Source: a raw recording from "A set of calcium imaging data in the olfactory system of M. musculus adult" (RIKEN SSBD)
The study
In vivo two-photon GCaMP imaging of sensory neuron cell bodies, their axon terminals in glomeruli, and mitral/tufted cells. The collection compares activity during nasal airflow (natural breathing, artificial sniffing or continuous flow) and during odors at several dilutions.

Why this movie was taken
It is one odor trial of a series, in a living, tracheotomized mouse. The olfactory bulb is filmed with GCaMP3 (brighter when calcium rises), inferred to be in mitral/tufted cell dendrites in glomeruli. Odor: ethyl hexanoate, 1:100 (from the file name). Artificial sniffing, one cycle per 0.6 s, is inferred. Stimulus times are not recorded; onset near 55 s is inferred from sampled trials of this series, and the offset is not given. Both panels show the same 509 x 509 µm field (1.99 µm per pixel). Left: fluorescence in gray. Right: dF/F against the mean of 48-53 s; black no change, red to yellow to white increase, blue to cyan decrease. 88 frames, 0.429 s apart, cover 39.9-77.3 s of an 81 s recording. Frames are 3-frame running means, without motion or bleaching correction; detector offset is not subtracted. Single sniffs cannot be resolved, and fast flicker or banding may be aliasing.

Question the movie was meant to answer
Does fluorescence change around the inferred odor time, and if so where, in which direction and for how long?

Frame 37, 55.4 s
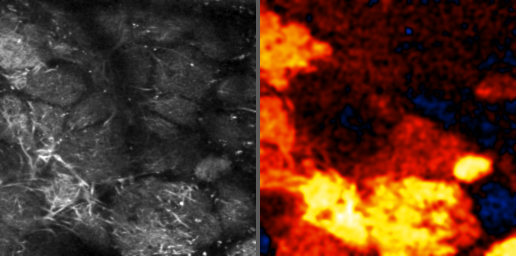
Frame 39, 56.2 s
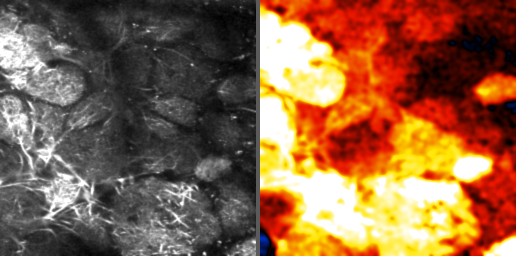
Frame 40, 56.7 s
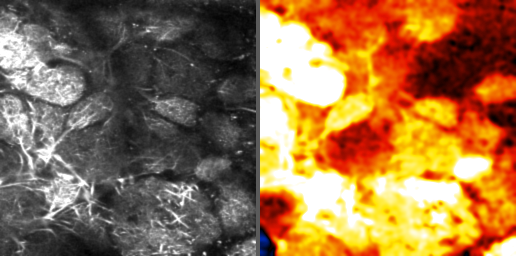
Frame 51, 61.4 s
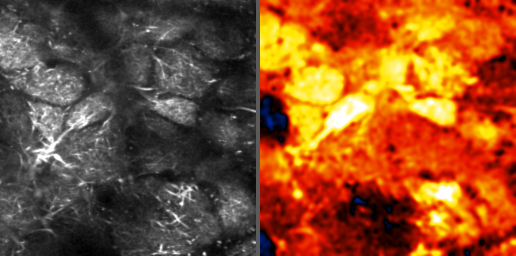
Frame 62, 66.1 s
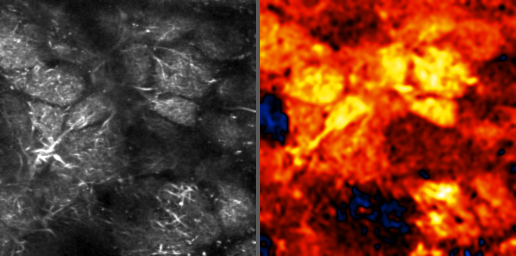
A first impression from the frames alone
The earliest responders are the glomeruli that come back after odor drive ends. Frames: all five were recruited by 55.4 s, before the compact, left-of-centre and upper-right glomeruli. All five lost calcium during the odor, some only partly, then gained it again from about 68.7-72 s. The late-recruited glomeruli either fade or go below reference in the same period. Inference: early onset suggests high receptor sensitivity, so these glomeruli may be driven at low odor levels on the way up and again on the way down, and be blocked or inhibited at the peak. Onset rank would then predict the after-response, and the bulb would replay a low-concentration map during clearance. Depolarization block, inhibition growing with excitation, and network rebound all remain possible.

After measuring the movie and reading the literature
Some first-responding glomeruli light up again later
In one mouse, five of the eight glomeruli that responded first to a strong fruity odor dimmed during the odor and brightened again as others faded, while none of the 14 later ones did; this held in three trials (four of eight at a stricter cutoff in one), and the cause is untested.

The tests that would decide the mechanism could not be run: no dilute or odor-free trial, odor measurement, sensory-terminal recording or second animal was available. What follows is a repeatable pattern in one field, with an untested cause.

A strong ester odor recruits nearly the whole field within about two seconds. Of 22 glomeruli I outlined, five of the eight earliest lost much of their calcium signal during the odor and gained it again later; none of the 14 later ones did. The same five returned in all three trials at a gain cutoff of 0.25 dF/F. In the weakest trial the left-edge glomerulus gained only 0.27, so a stricter cutoff leaves four of eight, and 0.6 leaves two. Regions were drawn after viewing, and the trials are repeats from one animal.

Early onset is thus nearly necessary but not sufficient. The large lower-centre glomerulus is second earliest every time and is nearly silenced, yet hardly returns. Only 25-41% of early area returns, although over 90% of returning area was early. Loss may matter as much as onset: with loss held constant the onset relation weakens to -0.18 to -0.44. It also weakens when gain is measured in raw fluorescence.

Could processing have made this? The three-frame average and row scanning blur onsets that differ by only a few frames, so exact ranks are soft; either scan correction leaves the correlation. Averaging cannot create a rise lasting seconds. Fixed projection scaling, saturation near 1% at the peak and unsubtracted offset alter sizes more than timing; trial offsets left the correlation intact. Drift is at most half a pixel. The excerpt ends at 77.3 s while some glomeruli still rise, so late returns may be missed and gains underestimated.

The late gain map resembles an early odor frame moderately, also after discarding falling pixels (rho 0.50-0.57). A slowly falling odor level that lets silenced, sensitive glomeruli resume would explain this. Block of sensory neurons and inhibition growing with drive both fit. Release from inhibition by late glomeruli, which fall most steeply at 68.3-68.7 s, is a serious rival, and rebound fits the left edge, which was below reference beforehand. An ordered replay is not established: return time against suppression depth gives p=0.083, and against onset p=0.35.

The nearest work opened, PMC11908152, shows that sensitive mitral/tufted glomeruli weaken at high concentration. Glomerular OFF responses are known but rare (PMC3578271). What remains new, within ten searches and partial reading, is their joining in time within a subset of first-recruited glomeruli. The source paper was not found, so its own figures may show it.

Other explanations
1. Release from inhibition by sustained glomeruli, about 30%. For: the late group falls most steeply at 68.3-68.7 s, around the first returns. Against: half-rises extend about 6 s beyond; it does not by itself select early glomeruli.
2. Intrinsic or network rebound without odor, about 15%. For: loss goes with gain; the left edge was below reference before returning in all three trials. Against: the other four were above reference in the main movie; none of the four ending below reference returned by 77 s.
3. Second odor arrival or line wash-out, about 7%. For: no stimulus record; it recurs at the same time in three trials, as any apparatus event would. Against: returns spread over 5 s while other responders fall.
4. Movement, focus or processing artefact, about 3%. Against: measured drift 0.5 px or less in main, neighbours move oppositely, same pattern in three trials.
Loss, not onset, may carry the relation: onset v gain given loss is only -0.33, -0.18, -0.44; loss v gain given onset is +0.35, +0.62, +0.24 (trials 9, 7, 8).

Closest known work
Nearest opened: PMC11908152 (passages read). Same: two-photon mitral/tufted glomeruli; about half weaken at high concentration, more so if sensitive, modelled by growing inhibition. Differs: concentration series, awake mice; the passages read report no return after odor. Left as new: loss and later return in time, confined to a subset of first-recruited glomeruli.
PMC3578271 (passages): OFF responses in 3% of responding juxtaglomerular cells and 2% of glomerular regions; no onset or loss link in the passages.
PMC12236928 (passages): earliest glomeruli stable across concentration, later ones suppressed; sub-second.
PMC6397952 (passages): some mitral/tufted cells report concentration decreases; no onset-rank link in the passages.
PMC6397951 (passages): glomerulus-specific latency, some glomeruli peaking long after offset.
PMC8059884 (passages): diverse slow glutamate time courses.
PMC5890244, PMC2656214: opened in passages, no matching return found.
Fly-larva depolarization block with offset re-activation is a memory lead that searches 18 and 21 did not return.

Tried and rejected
Onset as sufficient predictor: rejected, 3 of 8 earliest fail in each trial. Replay in onset order: not supported (p=0.35). Deepest-suppressed-last order: suggestive only (p=0.083), not claimed. Peak size alone: peak v gain rho 0.35-0.48; onset given peak stays -0.49 to -0.55. Dim baseline inflating dF/F: baseline v gain -0.12 to -0.23, not significant; but onset v raw-fluorescence gain is weaker, -0.47, -0.44, -0.49 (p=0.02-0.04), and with onset at 15% of own peak it is only -0.39 to -0.40 (p=0.06-0.08). Scan skew: either direction leaves rho near -0.5 to -0.65. Map match from falling pixels alone: rejected by clipping. Regions were drawn after seeing the movies, so p values are descriptive.

